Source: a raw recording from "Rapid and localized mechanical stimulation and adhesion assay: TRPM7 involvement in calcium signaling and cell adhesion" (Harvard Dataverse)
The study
The authors vibrate a soft gel beside human umbilical vein endothelial cells (HUVECs) with a glass probe and image intracellular calcium. One series varies the gel coating, to test the effect of adhesion; another compares siRNA against the ion channel TRPM7 with non-targeting siRNA.

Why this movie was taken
It is one of many single-field recordings, here from the control coating: 20 kPa polyacrylamide, crosslinker-activated and fully fibronectin-coated, no siRNA, 37 °C. Left: DIC. Right: same field, YPet/ECFP ratio of the Cameleon calcium sensor (higher = more calcium), log scale: blue ≤1.5, cyan 2.0, green 2.7, yellow 3.7, red ≥5. Brightness follows sensor fluorescence; colour in dim areas is unreliable. 40x widefield, about 0.4 µm per pixel (inferred). The 23 frames are unevenly spaced over 455 s: frames 1-5 every 30 s (0-120 s), a pause, frames 6-20 about 5-10 s apart (236-365 s), then every 30 s. The stimulus fell in the pause: a probe set about 6 µm from the cell edge vibrated briefly (about 207 Hz) and was lifted. The vibration is not filmed and the probe's position is not logged. Fluorescence was smoothed and background-subtracted, without bleach or drift correction.

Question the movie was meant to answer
Does the calcium ratio in the cell differ before and after the vibration and, if so, where and for how long?

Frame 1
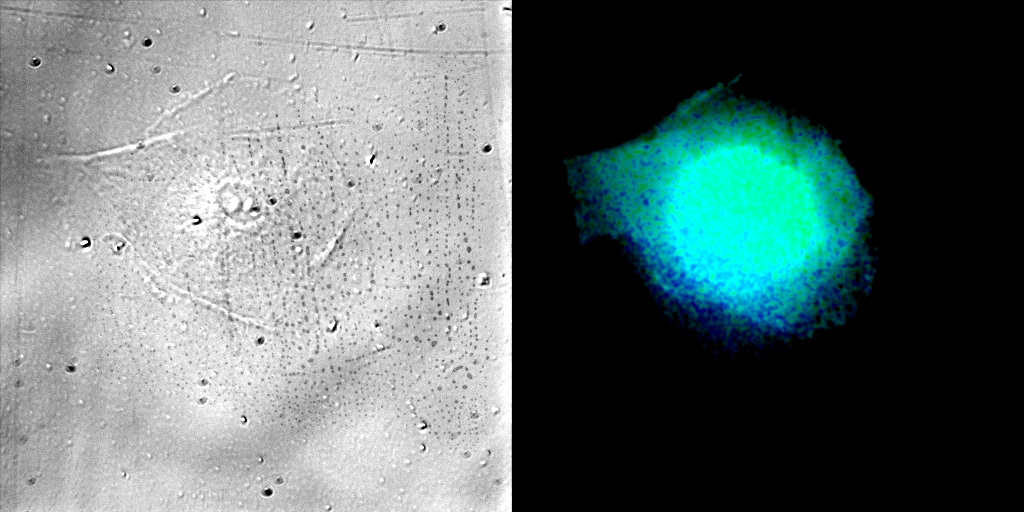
This is a single endothelial cell, spread and anchored through integrins to fibronectin on a soft gel. Endothelial cells normally hold cytosolic calcium near 100 nM, because pumps in the plasma membrane and ER (PMCA, SERCA) clear it against steep gradients. A brief opening of membrane channels or ER release channels can therefore raise it quickly. The Cameleon sensor reports this: calcium-bound calmodulin folds onto its partner peptide, bringing ECFP and YPet together and raising the ratio.

The vibration will strain the gel, and the adhesions should pass that force to the actin cytoskeleton and membrane. Mechanosensitive channels, with TRPM7 the study's candidate, might then admit calcium, and ER release could amplify it.

For now the cell appears to be at rest. It is broadly spread, roughly 120 µm across, with ridged margins and a nucleus containing prominent nucleoli. The ratio is about 2 through the central cell body, where sensor signal is strongest, probably because the cell is thickest there, and no local hotspot stands out. It reads slightly higher on one flank of this region than toward the lower margin, but a single frame cannot separate a real calcium gradient from uneven background. The speckled, lower values in the thin periphery come from dim signal and say little about calcium there.

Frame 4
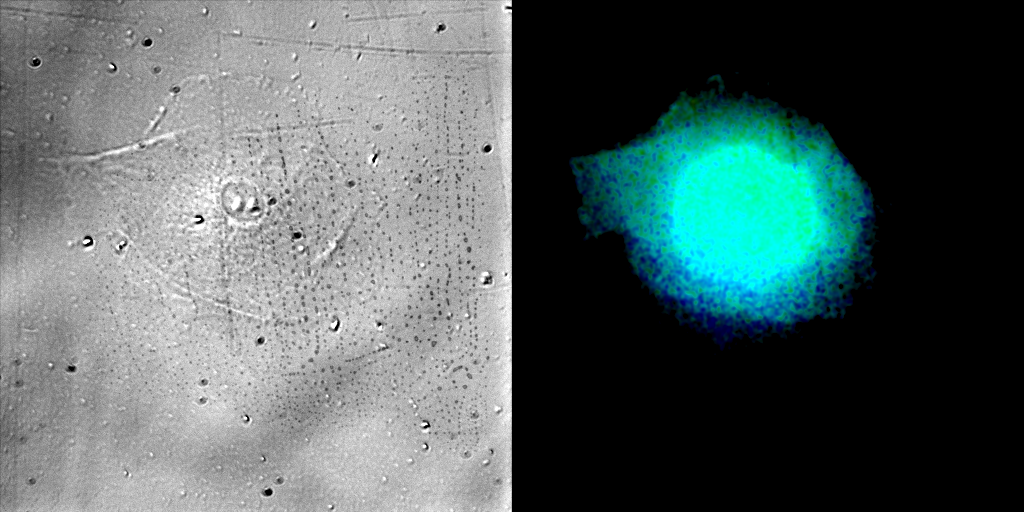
The cell is holding its calcium at rest while its edge keeps remodelling. The ratio through the central body, nucleus included, stays near 2 through the first 90 s, with no flash, wave or lasting hotspot in the sampled frames, so leak and release into the cytosol appear balanced by pumping. A brief transient between samples, 30 s apart, could be missed. The slightly higher flank persists, which makes a passing calcium event there unlikely, though a fixed optical bias remains possible.

The margin is less quiet. On one side a long, straight ridge has already collapsed by the first 30 s image, leaving a thin, rounded, finely beaded edge; over the next minute a short ridge gathers again near its base, where it meets the long ridge of the pointed corner. The ridge along the opposite margin also fades, while the corner ridge persists. These ridges are probably ruffles or folded lamella, built by actin assembly and flattened as tension and adhesion shift, so one stretch of edge can fold, flatten and refold within 90 s. A small focus change could contribute to the fading, but not to the new outline. This remodelling precedes the vibration, so later edge movement alone cannot be credited to the stimulus.

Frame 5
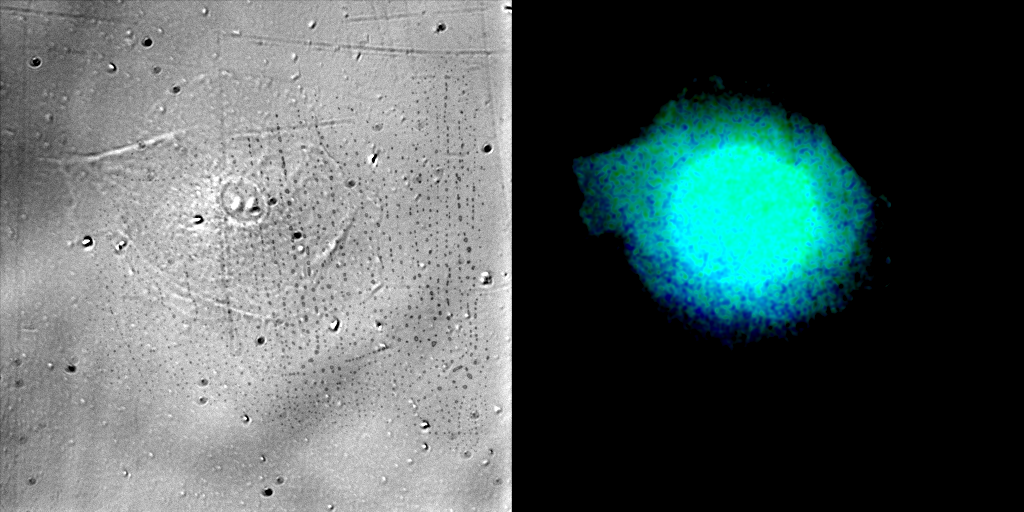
The cell is still at calcium rest in the last image before the stimulus, at 120 s by the recording schedule. The ratio stays near 2 across the central body and nucleus, with the same slight tilt and no focal rise or spreading wave. Leak and pumping therefore remain balanced as far as this sampling shows, and the small shifts in the dim periphery are within noise.

The edge keeps remodelling without a matching calcium change. Beside the rounded, beaded margin, the short ridge has disappeared, leaving a fainter, smoother edge, while the long ridge into the pointed corner holds. The ruffle has probably flattened into the lamella as its actin disassembled or spread, while the corner ridge stays under tension between adhesions. The tip of that corner has drawn in by about 3 µm since the start, so the cell is already withdrawing a protrusion at resting calcium. Any calcium microdomain driving this could be too small or brief to resolve here.

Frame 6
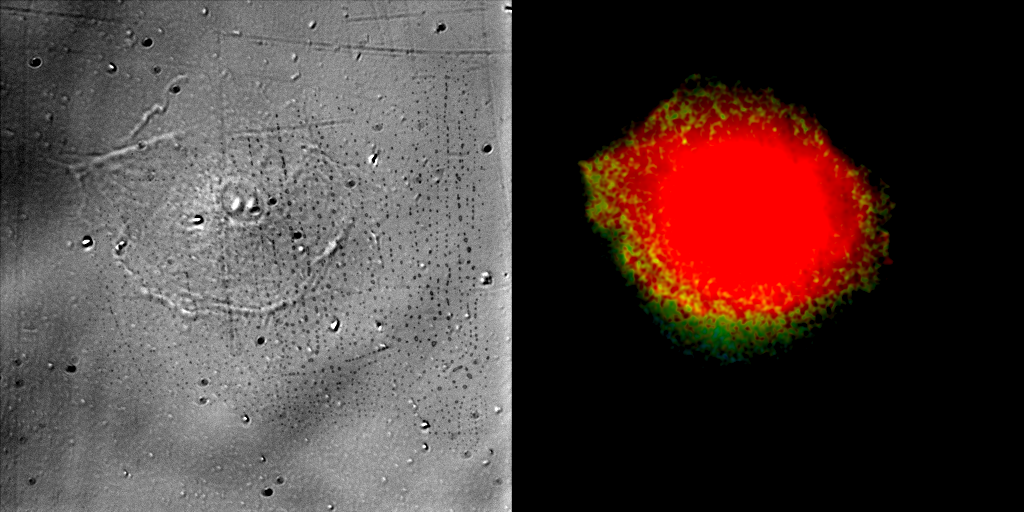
The cell has flooded its cytosol with calcium. By the recording schedule this is frame 6 at about 236 s, the first image after the vibration; imaging resumed as soon as the probe was lifted, so the rise is probably only seconds old. The ratio has jumped from near 2 to at least 5 across the whole central body, nucleus included, and the whole periphery has risen too. Such a shift far exceeds baseline flicker. Entry through strained membrane channels, amplified by ER release, is a likely cause: in earlier work with this device, removing external calcium mostly abolished the response, while blocking stretch-activated channels, phospholipase C or ER refilling left mostly local or fewer global rises (PMC3203865). One frame cannot separate these here or exclude transient membrane damage. The start of the rise fell in the pause, and the clipped scale hides gradients within the body. The lower margin reads less, as it did at rest, so it does not reveal the stimulus side.

The edge has buckled: a new kinked ridge branches off the corner ridge along the margin where the earlier ruffle had flattened, and a raised arc lines the lower side. Calcium–calmodulin activation of myosin could be pulling the margin inward, though mechanical strain or continuing ruffling could contribute. The nucleus stays in place and the cell remains spread, so most adhesions have probably held.

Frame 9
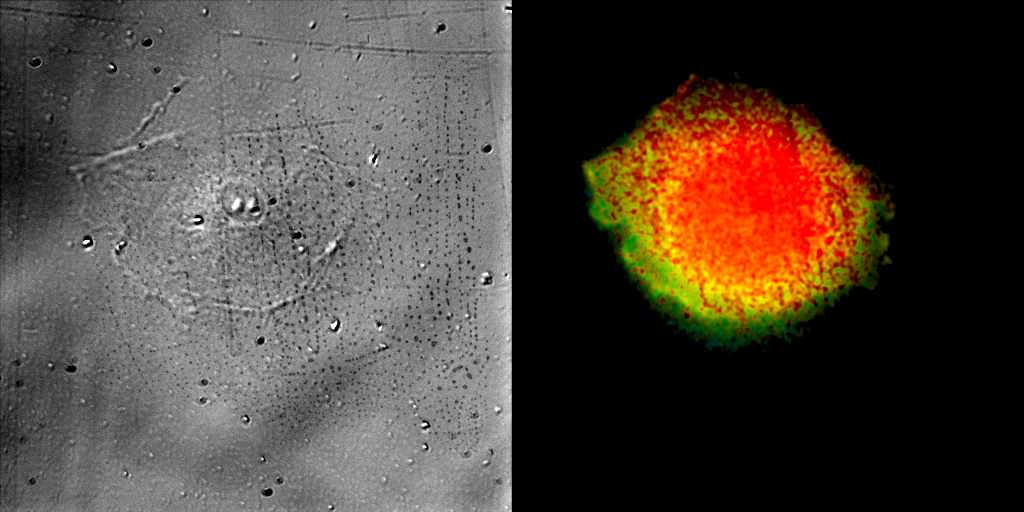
The cell finishes its calcium rise and begins clearing the load. Between about 236 and 241 s the lamella of the upper flank is still gaining calcium, climbing from about 4.7 toward the ceiling, while the lower margin is already falling. The rise therefore probably reached the upper flank last, as if calcium had spread from the lower side; in another coated cell given this stimulus, a rise starting at one edge crossed the body in seconds. A shift between the two sensor channels could mimic part of this.

By 255 s, 19 s after the first post-stimulus image, the central body, nucleus included, has dropped below the display ceiling to about 4.7 and the lower margin to about 3.6. Removal now exceeds entry and release, probably as channels close and PMCA and SERCA work against the high load. This recovery argues against a large, lasting membrane tear, though not a small resealed one. The fall spreads inward from the lower side while the upper flank stays near 5. However, the cell showed the same tilt at rest, and clipping hides the earliest decline, so slower clearance there is unproven.

The margin is also reshaping: the kinked ridge beside the pointed corner straightens, and the sensor outline along it becomes straighter, while part of the lower arc fades. Actomyosin tension between adhesions could draw that edge taut, or buckled membrane could be settling back. The cell stays spread, so anchorage holds.

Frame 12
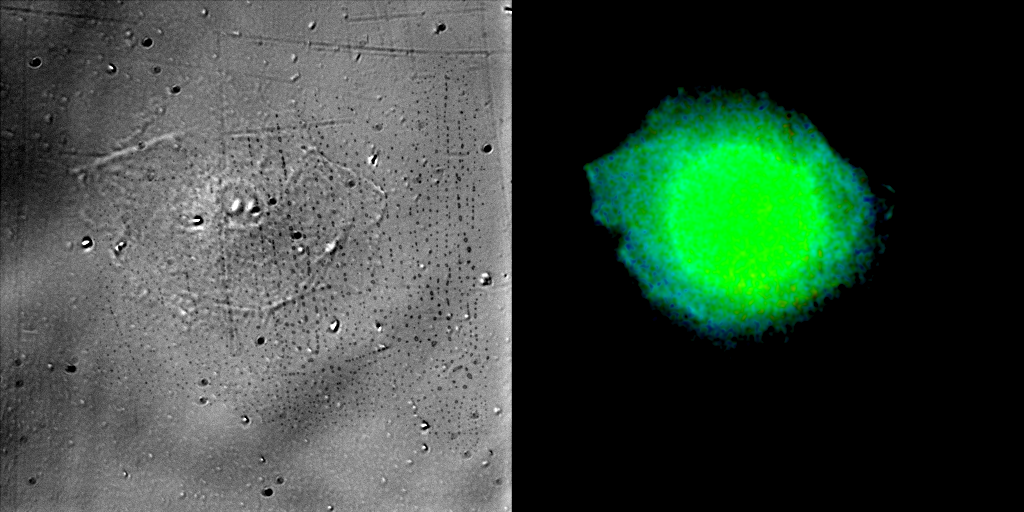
The cell clears most of its calcium load between about 255 and 285 s. The ratio in the central body, nucleus included, falls from about 4.7 to 2.6, by roughly 0.5 in the first 10 s and 0.8 in each of the next two, and stays above its resting value near 2. PMCA and SERCA now outpace any remaining influx or release. The smaller first step may reflect a near-saturated sensor or the last of the entry and release. The periphery drops to about 2.2, as expected where thin lamella gives the pumps more membrane per volume, but dim signal could exaggerate this.

The upper flank's excess disappears, leaving the body nearly even, slightly higher toward the lower side. A fixed optical bias therefore cannot explain all of the earlier tilt.

The outer branch of the ridge pair by the pointed corner fades to fragments as the sensor outline at its far end draws back, suggesting local retraction or thinning, although the sensor also dims as calcium falls. A fine angular ridge sharpens along the opposite upper flank, probably actin-rich membrane folding, though calcium's role is uncertain.

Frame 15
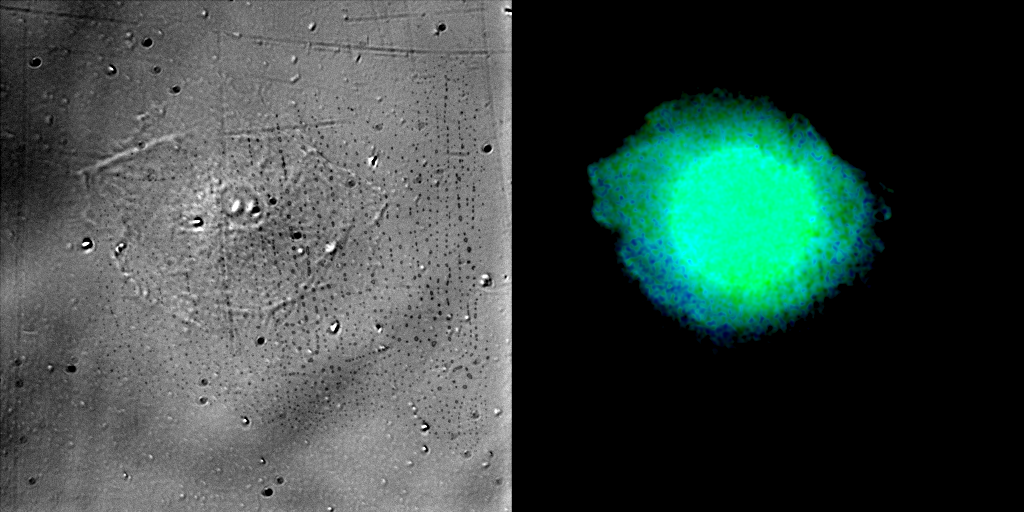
The cell is nearing calcium rest, and clearance is slowing as it does. The ratio in the central body, nucleus included, drops from about 2.6 to 2.3 in the first 10 s, then only to about 2.2 over the next 20 s, reaching that level at about 315 s. PMCA and SERCA move less calcium as their substrate falls, so the gap between removal and leak should narrow. Store-operated entry, which often follows ER depletion in endothelial cells, could also be holding the ratio slightly above 2. There is no second rise or wave, so any such entry is modest.

The body's lower rim lags at first, then nearly evens out. This reverses the resting tilt, so calcium may have persisted longer there, although drift between the two channels could contribute.

The long arm of the angular ridge on the upper flank fades and breaks up, while its short arm sharpens briefly and then softens, so that fold was short-lived. The pointed corner draws in slightly while fine lines appear inward from it, possibly actin bundles or wrinkles under tension. The spread outline otherwise holds.

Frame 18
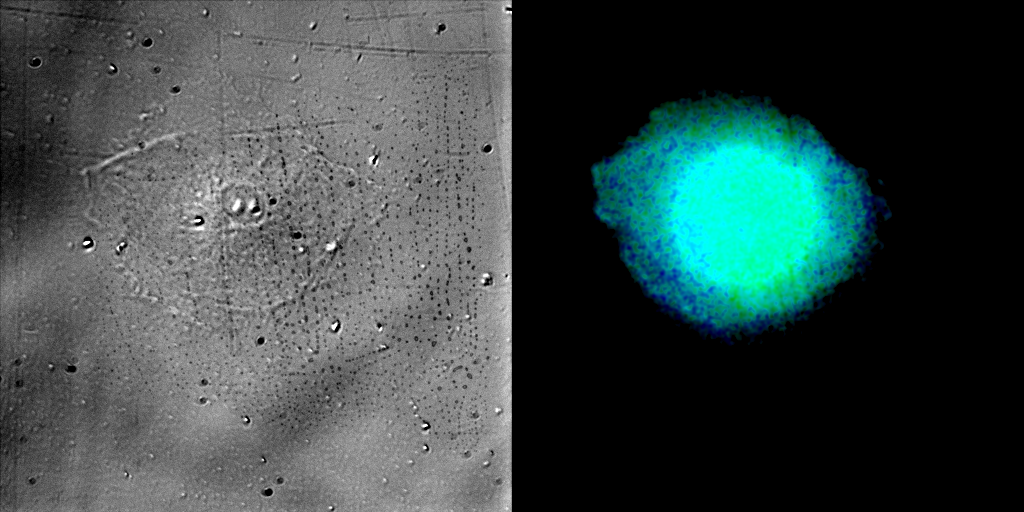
The cell has returned to calcium rest by about 345 s, some 110 s after the first post-stimulus image. The central body, nucleus included, eases from about 2.2 to just under 2.1, the level it held before the vibration, so pumping and leak are probably rebalanced. The path is not smooth: the ratio dips, recovers slightly, then dips again across the whole cell. With no focal origin or wave, these steps of a few hundredths fit measurement flicker better than renewed calcium oscillation. Any remaining store-operated entry must be small, although uncorrected bleaching limits any claim of exact recovery.

The lower rim still reads slightly above the opposite part of the body, so the reversed tilt persists weakly; its cause remains unresolved.

The ridge fragments along the lower side and the far flank fade, while the corner ridge holds and the margin below it becomes more clearly outlined. Folded membrane is probably relaxing as actin reorganises, though a slight focus shift may contribute. The corner tip keeps creeping inward, but the otherwise unchanged spread indicates that anchorage persists.

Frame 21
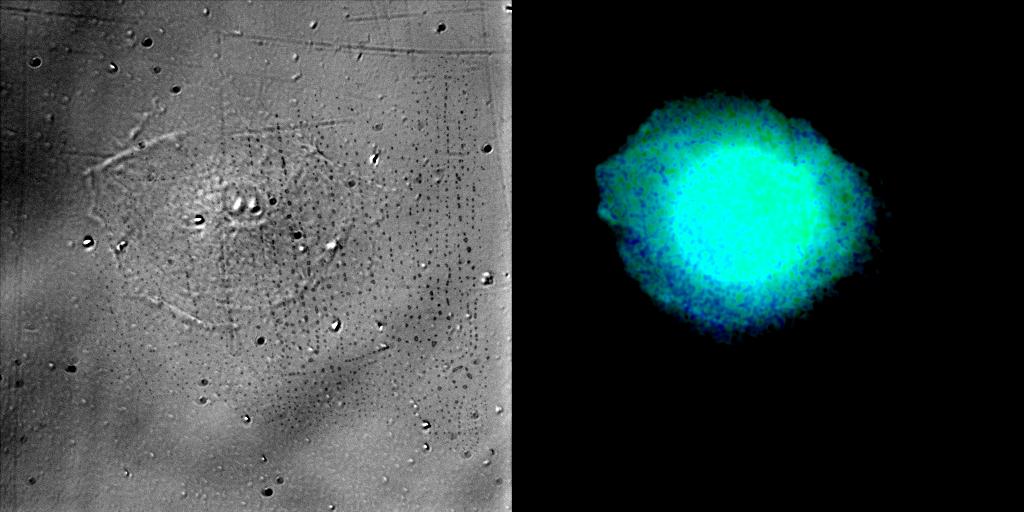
The cell stays at calcium rest from about 345 to 395 s: the ratio in the central body, nucleus included, remains just under 2.1, where it was before the vibration. Pumping and leak are probably balanced again, with no sustained entry large enough to raise the global signal. Whether the ER has refilled cannot be seen, and uncorrected bleaching limits any claim of exact recovery.

The lower rim's excess fades, leaving the flank opposite the pointed corner slightly higher. The reversed tilt was therefore temporary, although shifting registration could explain it as well as slow local clearance.

The margin stays active without a calcium rise. A ridge lengthens along the lower side nearest the pointed corner, and a short branch sharpens outside the corner ridge. These are probably renewed ruffles or folds built by actin, as at baseline, so the cell does not need elevated bulk calcium for such remodelling.

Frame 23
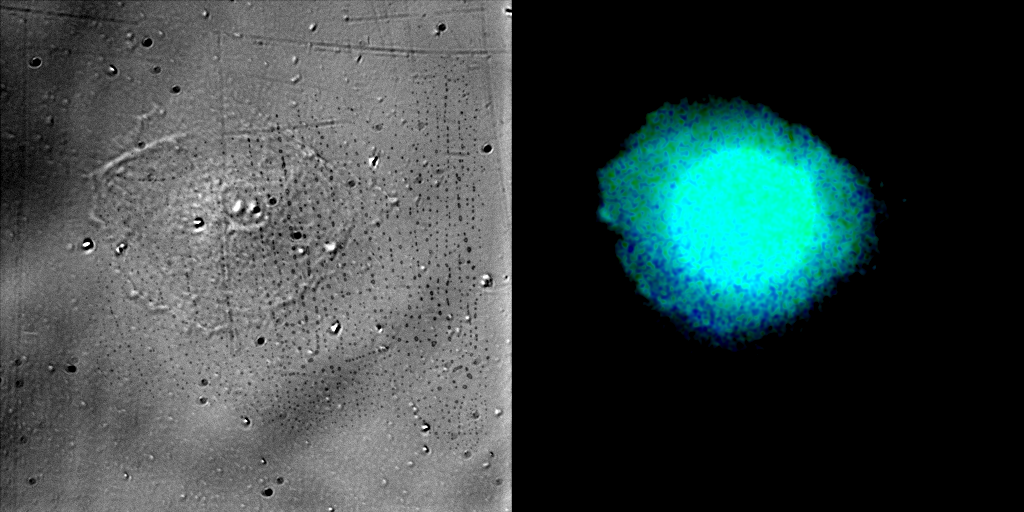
The cell stays at calcium rest for the last minute of the recording, roughly 395 to 455 s by the schedule. The ratio holds near 2 through the central body and nucleus, with the same slight excess opposite the pointed corner that it showed at rest and no rebound, wave or hotspot. The vibration was therefore followed by one cell-wide rise that cleared within about 110 s of the first post-stimulus image. PMCA and SERCA probably did the clearing, but the movie cannot identify the entry route, the exact site of origin or any role of TRPM7, and brief events between samples could be missed.

The margin keeps remodelling at resting calcium. The straight ridge on the lower side breaks down first, leaving a scalloped, beaded edge, much as another ridge did before the stimulus. The corner ridge bows slightly as its tip continues inward, and the branch outside it stays distinct. Actin turnover and shifting tension probably drive this, though focus may contribute. The cell stays broadly spread, so lasting large-scale detachment is unlikely.

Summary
This spread endothelial cell kept cytosolic calcium low by balancing leak and release against pumping. The sensor ratio stayed near 2 through the baseline (frames 1–5, 0–120 s by schedule). In frame 6 (about 236 s, labelled 103 s), the first image after the vibration, calcium had risen across the cell, reaching at least 5 in the central body. The upper flank's lamella was still rising at 241 s while the lower margin was already falling. Gel strain passing through adhesions to membrane channels, with ER release amplifying entry, is a plausible route and the one inhibitors supported in earlier work with this device (PMC3203865), but most of the rise was not imaged.

Removal then exceeded supply. The ratio fell to about 4.7 by frame 9 (255 s), 2.6 by frame 12 (285 s) and 2.2 by frame 15 (315 s), and was back at its resting level by frame 18 (345 s). It stayed there to 455 s without a second rise. PMCA and SERCA probably did this work. Marginal ridges formed and flattened before, during and after the calcium rise, while the cell stayed spread.

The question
Yes: calcium differed after the vibration. The movie answers this clearly for a global change, and only partly for where and how long. Frames 1–5 give a steady ratio near 2; frame 6 shows at least 5 throughout the central body, nucleus included, with the whole periphery raised. The body leaves the display ceiling between 241 and 255 s and regains its resting ratio by about 345 s, some 110 s after frame 6. Its start was missed, but imaging resumed directly after the stimulus, so the missed part is probably short. The order at the margins, lower side falling first and upper flank peaking last, suggests spread from the lower side; the probe's position is unlogged, so this is a guess. The true peak was lost to the display ceiling, and peripheral values are less reliable.

Cause is likely, not proven: this is one cell without an unstimulated control. Other stimulated cells in the dataset vary. One coated cell from the same day shows a rise that starts at one edge, crosses the cell within about 5–10 s and clears in about 30 s; two others show little or no response. Late rises long after the stimulus, in one of those two and in a low-fibronectin cell, show that calcium can also rise without immediate vibration. TRPM7 was not tested.

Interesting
1. The pointed corner retracts steadily, its sensor-filled tip withdrawing about 12 µm while the opposite margin stays put. It retracts about 3 µm before the stimulus (up to about 1.4 µm/min) and continues at about 2 µm/min afterwards. The cell may be losing a protrusion by adhesion turnover that began before the calcium rise and was at most modestly quickened by it. Fairly sure of the retraction, less of its independence; test with paxillin imaging, sham stimulation and BAPTA.

2. Calcium seems to follow an order across the cell: the lower margin falls first and the upper flank peaks last, yet the lower body then stays slightly higher from about 275 to 345 s, reversing the resting tilt. A wave from the lower side, followed by local entry or slower pumping there, could cause this. Low confidence, because registration between channels may shift; test with registered raw channels, a logged probe position, imaging through the vibration and SERCA inhibition.

3. Ridges collapse into beaded edges both at baseline, once within 30 s, and after recovery, so this remodelling may not need raised bulk calcium. Moderately confident, since focus may contribute; test with an actin reporter and a membrane-targeted calcium sensor.

